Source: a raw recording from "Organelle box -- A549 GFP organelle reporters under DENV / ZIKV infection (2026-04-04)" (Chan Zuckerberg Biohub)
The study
Live human lung adenocarcinoma A549 cells, each well carrying one GFP-tagged organelle marker, were imaged in 3D every 6 h on a spinning-disk confocal, either uninfected or after adding Dengue or Zika virus. The collection allows organelles and cell form to be compared across conditions; this is one of 18 Dengue fields with this marker (wells B2 and B5), and it was not chosen for what it shows.

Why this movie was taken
It records one Dengue field in well B2. Left panel: GFP-tagged GOLGA2, a Golgi apparatus marker, as the archive's maximum projection, which may not span the whole cell depth; shown reduced in size, gamma 0.7, fixed contrast, brightest parts can saturate. Right panel: label-free phase of the same field, one plane, reconstructed from brightfield. 0.352 µm per pixel. Five frames at 0, 6, 12, 18 and 24 h after the first frame; filming began a few hours after virus was added, exact delay and dose not given. No channel reports which cells are infected. Cells can move, divide or detach unseen between frames. No correction for bleaching, drift or focus was added.

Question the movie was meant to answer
Do the form, position or brightness of the Golgi marker, and the shape, number or texture of the cells, change over 24 h in a Dengue-exposed well, and if so, when and in which cells?

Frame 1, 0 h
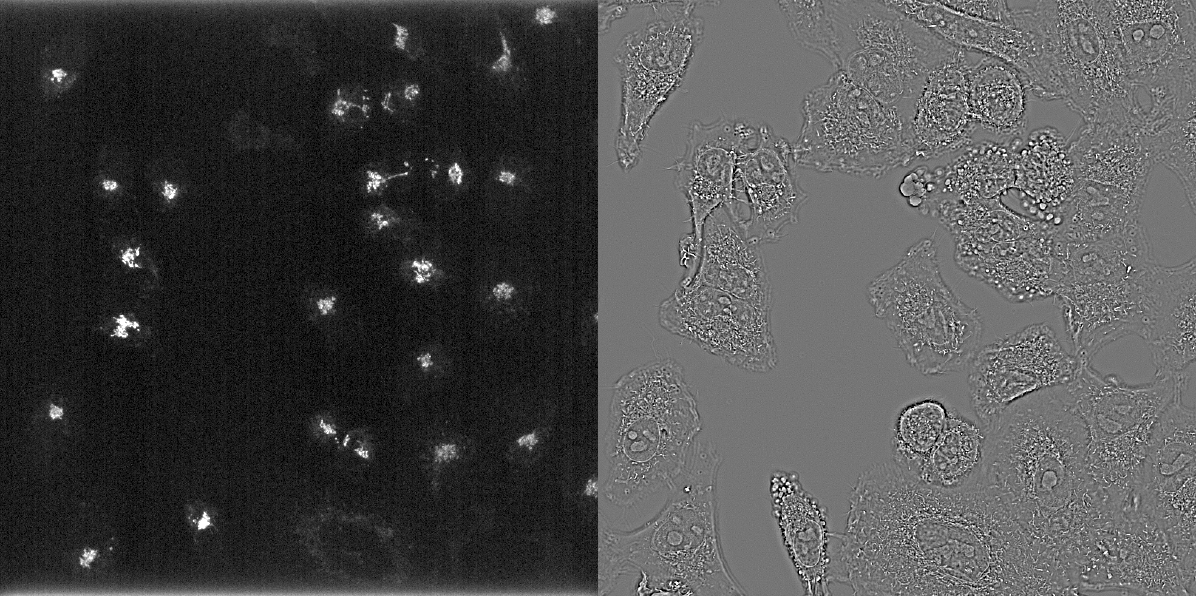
These A549 cells are epithelial cells carrying GFP on GOLGA2 (GM130), a matrix protein on the cis face of the Golgi that helps tether incoming ER-derived vesicles and link stacks into a ribbon. Dynein normally gathers that ribbon near the centrosome, beside the nucleus. Dengue depends on this route: in other work, its RNA replicates on remodelled ER membranes, and new virions pass through the Golgi, where furin cleaves prM in the trans-Golgi network (PMC12670889). The experiment asks whether that load, or the cell's response to it, rearranges the Golgi or damages the cell.

A few hours into exposure, most cells keep an intact Golgi, a compact knot of bright elements, one per cell. The clearest departures fit recent division. Three touching pairs, two of rounded cells and one blebbing pair in the upper cluster, each hold a Golgi knot per cell with fragments or a drawn-out strand between the knots, as daughters reassembling the organelle would. One very large, flat cell shows only dim, dispersed marker, from weak expression or a scattered Golgi.

Most cells are spread and well attached. The large surface blebs on that upper pair probably belong to daughters respreading after mitosis: an uninfected well of the same experiment shows a blebbing pair with the same split Golgi. A lone narrow cell also blebs, for no clear reason. Infection is unmarked, so blebbing alone reports neither virus nor stress.

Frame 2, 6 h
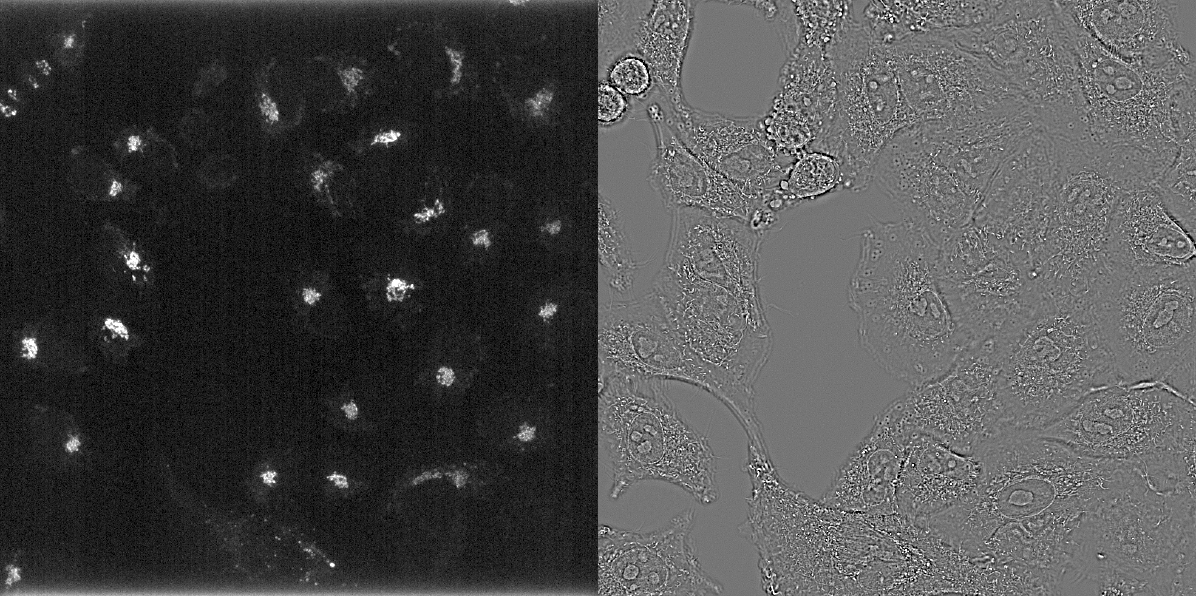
Over these six hours the cells mostly recover or keep their Golgi architecture, and the monolayer spreads, cutting open ground from about 25% to 14% of the field. Where rounded pairs and a blebbing cluster stood, flat cells now lie, mostly with one compact knot each. The earlier strands and fragments there are gone, which supports daughters reassembling a Golgi after division, although six-hour gaps prevent certain matching.

A new rounded, touching pair at the upper left edge contains several separate Golgi pieces, probably another late division. In other work, phosphorylation of GM130 helps suppress vesicle fusion at mitosis (PMC6754406) and phosphorylation of GRASP65 unlinks the ribbon (PMC13025926), so such fragmentation needs no virus. Blebs also appear on a nearby cluster whose marker is very dim; the cause is unclear.

One flat cell has probably drawn its Golgi from a knot into an arc along its nucleus. The giant cell, if it is the same one, keeps a dispersed marker that now includes bright beads. Neither shows a field-wide Dengue effect.

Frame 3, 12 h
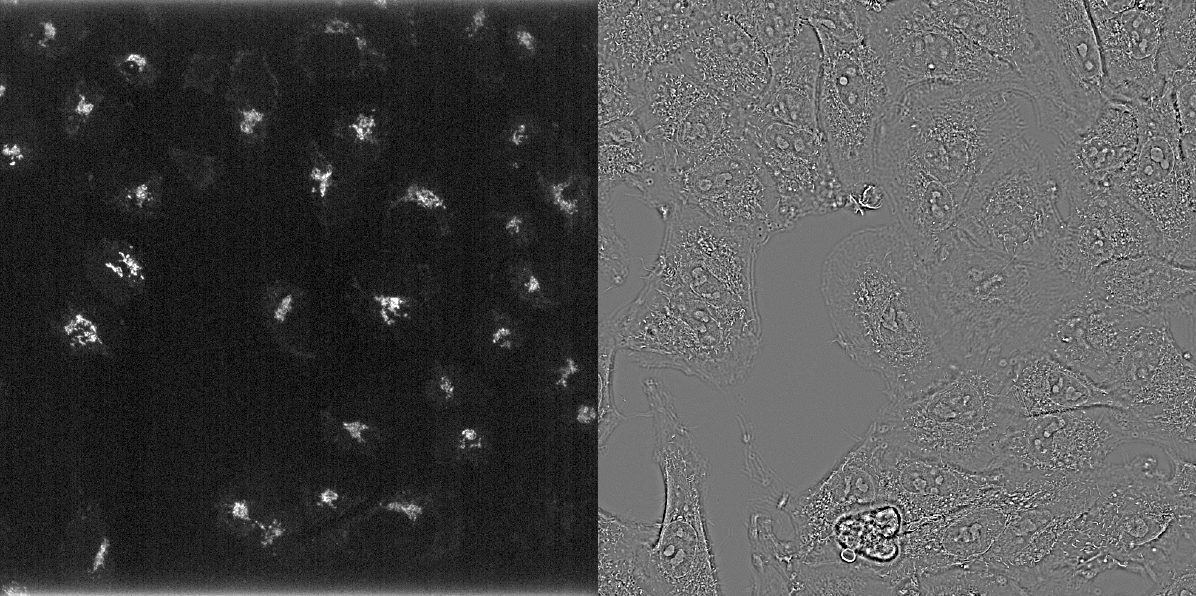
Several cells are loosening the Golgi ribbon while staying attached. In the two adjoining flat cells of the left-hand island, dense GOLGA2 knots with a few satellites have opened into separate strands in one cell and a wide mesh in the other. Open Golgi become commoner across the field, though compact ones persist and the marker stays juxtanuclear. Neither island cell is rounded, so this is not the breakup of mitosis itself. In other cells the Golgi spreads around the nucleus from S phase into G2 (PMC7290758), and flattening or migration can also reshape it. Yet Golgi in two uninfected fields stay compact at this time while those cells also grow and spread, so altered membrane traffic during Dengue infection is a reasonable guess, unproven here without an infection marker.

The giant cell has probably collapsed: its broad body and dispersed marker are gone, thin remnants trace its former edge beside a wider gap, and a blebbed, rounded clump holding GOLGA2 fragments lies close to where its nucleus was. That suggests a dying cell, of unknown cause and uncertain identity. Its scattered Golgi need not have been early damage, because a similar giant cell with dispersed marker in an uninfected well is still attached at 12 h.

Flat cells with mostly compact Golgi now occupy the upper-left area of the former rounded pair, consistent with completed division.

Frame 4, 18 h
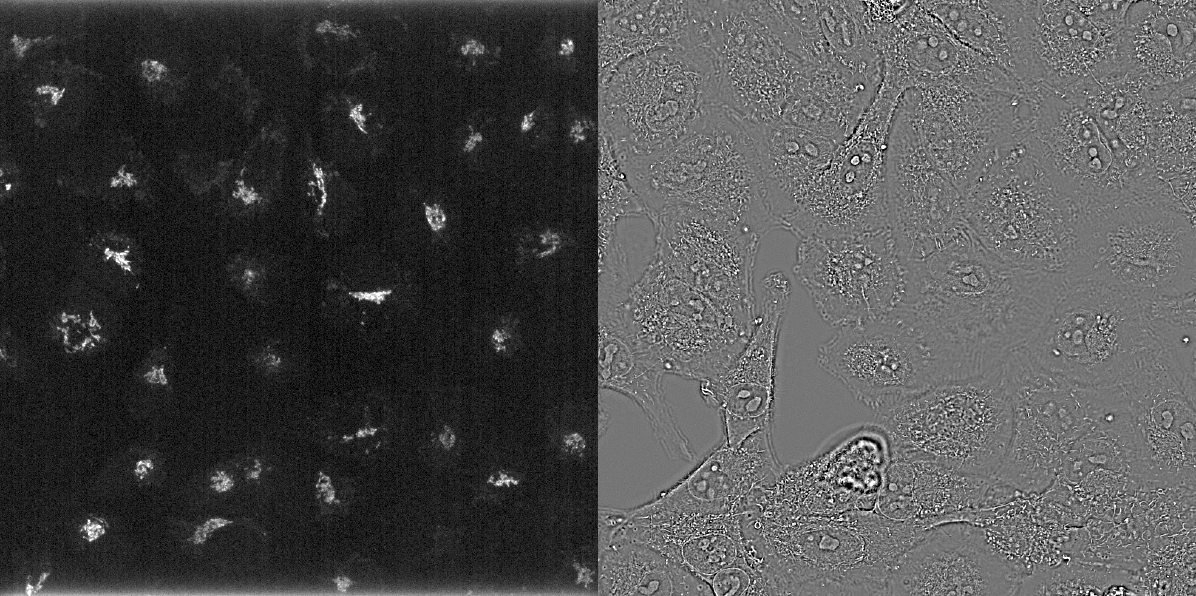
The Golgi changes now run in opposite directions in different cells, while the field as a whole stays about as open as at 12 h. In the left-hand island, the cell with the mesh opens it further into a broken ring some 15–18 µm across, while its neighbour draws its strands together. Right of the gap, one cell has probably packed an open, branched Golgi into a dense bar, while a lower neighbour stretches a compact one into a broken line. Loosening is therefore partly reversible in single cells, as expected when ribbon shape follows microtubules, cell spreading or the cell cycle. It has not reversed overall, and Golgi in two uninfected fields remain compact, so a Dengue effect in a subset of cells remains possible.

The large cell bordering the gap has probably divided: two smaller flat cells occupy its place, each with a dim, granular Golgi holding roughly half the earlier signal. Splitting the tagged protein and incomplete reassembly would explain this, though mitosis fell between frames.

An elongated cell now extends into the gap, and open ground falls from about 11% to 4% of the field, which suggests active migration and spreading. The blebbed clump persists with weaker marker fragments, as a dead cell losing its contents would, but neighbouring cells remain attached, so death is not spreading visibly within the field.

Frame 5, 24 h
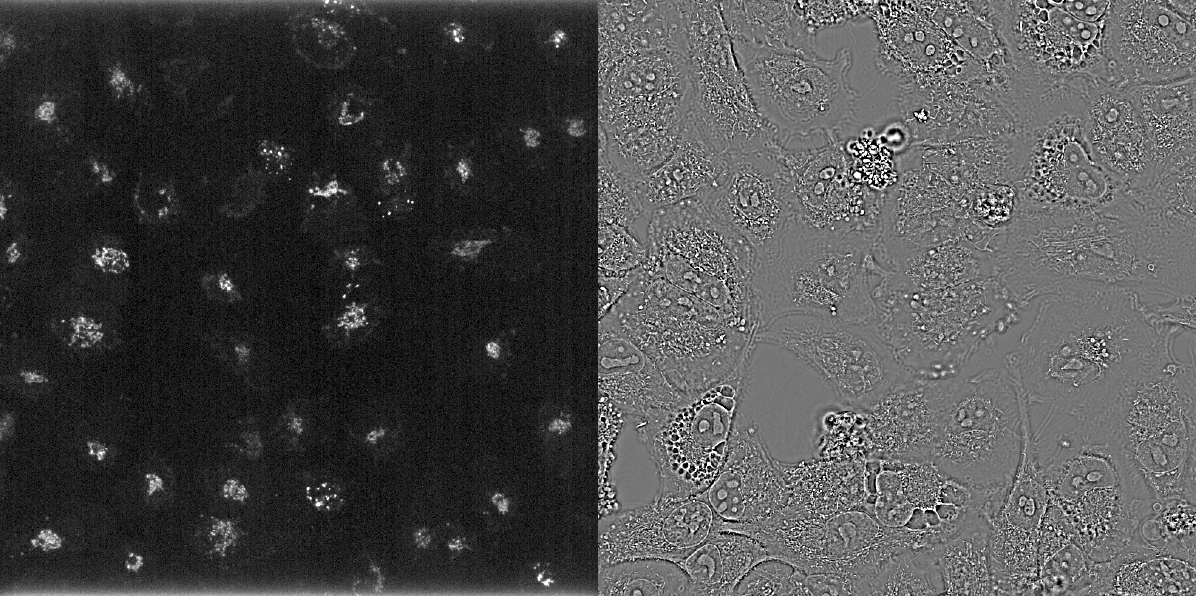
A subset of cells now enters a distinct stress state: their cytoplasm fills with large, clear vacuoles packed around the nucleus. At least four cells that remain attached show this, including one beside the persisting gap and two at upper right, whereas nothing comparable was evident at 18 h. Swollen ER or endolysosomes could produce it. Zika causes ER-derived vacuolation in other work (PMC6971992). Similar cells appear by 24 h in Dengue fields from this well and another, but not in two uninfected fields, so infection is the leading guess; without an infection marker or membrane label it is not proven.

The Golgi does not respond uniformly. The vacuolated cell low in the field carries GOLGA2 as scattered puncta, while those by the gap and at upper right keep compact knots, so vacuolation need not disperse the Golgi. In the left-hand island the broken ring has drawn in to a granular cluster, and its neighbour's strands have become a rounded mesh. Where the dense bar lay, two adjoining granular cells now each hold a Golgi cluster with dots between them, the pattern of the 0 h daughter pairs, so that cell has probably divided.

Two new blebbed clumps, both with punctate marker, probably mark dying cells, so my 18 h remark that death was not spreading no longer holds.

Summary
GOLGA2 (GM130) marks the cis-Golgi. Microtubules and dynein normally gather Golgi stacks into a ribbon beside the nucleus, and mitosis takes that ribbon apart. Dengue virions mature through this organelle, so infection could disturb it. From 0 to 6 h most cells kept one compact Golgi, while the pieces in rounded or blebbing pairs fit division and reassembly. By 12 h several attached, unrounded cells had opened their ribbon into strands or meshes. At 18 h single cells went both ways, one left-island cell forming a broken ring as its neighbour condensed, but the field stayed more open than at the start. Meanwhile cells spread, migrated and probably divided, and open ground fell from about 25% to 4% of the field. A giant cell with dispersed marker disappeared by 12 h, probably by dying. At 24 h the state shifted: several attached cells filled with large vacuoles, two new blebbed clumps with punctate marker appeared, and more Golgi looked granular or punctate. Many neighbours remained flat, with a juxtanuclear Golgi.

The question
The movie answers this partly. Golgi form changes in individual cells from 12 h, and scattered puncta become commoner at 24 h. Position stays mostly juxtanuclear. Two uninfected fields keep compact Golgi throughout, while two other Dengue fields and a Zika field also loosen, more clearly in the Dengue fields, so the loosening goes with the infected wells in this small sample. Golgi dim by about a third over 24 h here, but as much in the uninfected fields, so dimming is not a Dengue effect; bleaching, division or crowding may cause it. Cell number rises overall despite some deaths. The clearest change in cell texture is vacuolation in a minority of cells at 24 h, including one beside the gap, one low in the field and two at upper right. It recurs in both other Dengue fields and is absent from the uninfected ones. No single cell can be called infected, because infection is unmarked and six-hour gaps limit tracking. Other work supports the link in principle: Dengue and Zika disperse GM130 in Vero and BHK-21 cells by 48 h (PMC8648732).

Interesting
1. Vacuolation and Golgi dispersal can separate. At 24 h, vacuolated cells by the gap and at upper right keep compact knots, while the lower one has puncta. The vacuoles may be swollen ER or endolysosomes. I am confident of the contrast, not of its cause. ER and LAMP1 markers with Dengue NS3 or envelope staining would test it, with uninfected wells scored the same way.

2. Dispersed marker is a poor sign of coming damage. The giant cell had it before its probable death, and a cell at the upper edge shows dim marker around its nucleus at 12 and 18 h, then puncta and probable vacuoles at 24 h. But a giant flat cell in an uninfected well keeps a dispersed marker for the full 24 h and stays attached. Confidence is low: three cells, two with uncertain identities. Imaging every 10–15 min with a caspase or membrane-integrity reporter would show the order.

3. The Golgi in neighbouring left-island cells diverges at 18 h, one opening to a ring and the other gathering, and at 24 h the ring has drawn in again, leaving both as granular or meshed clusters of similar size. Cell-cycle phase could explain this, since a Golgi spread around the nucleus is typical of G2 in other cells (PMC7290758), but neither cell had divided by 24 h. I am fairly sure of the sequence; a FUCCI reporter with centrosome and microtubule labels would test the cause.

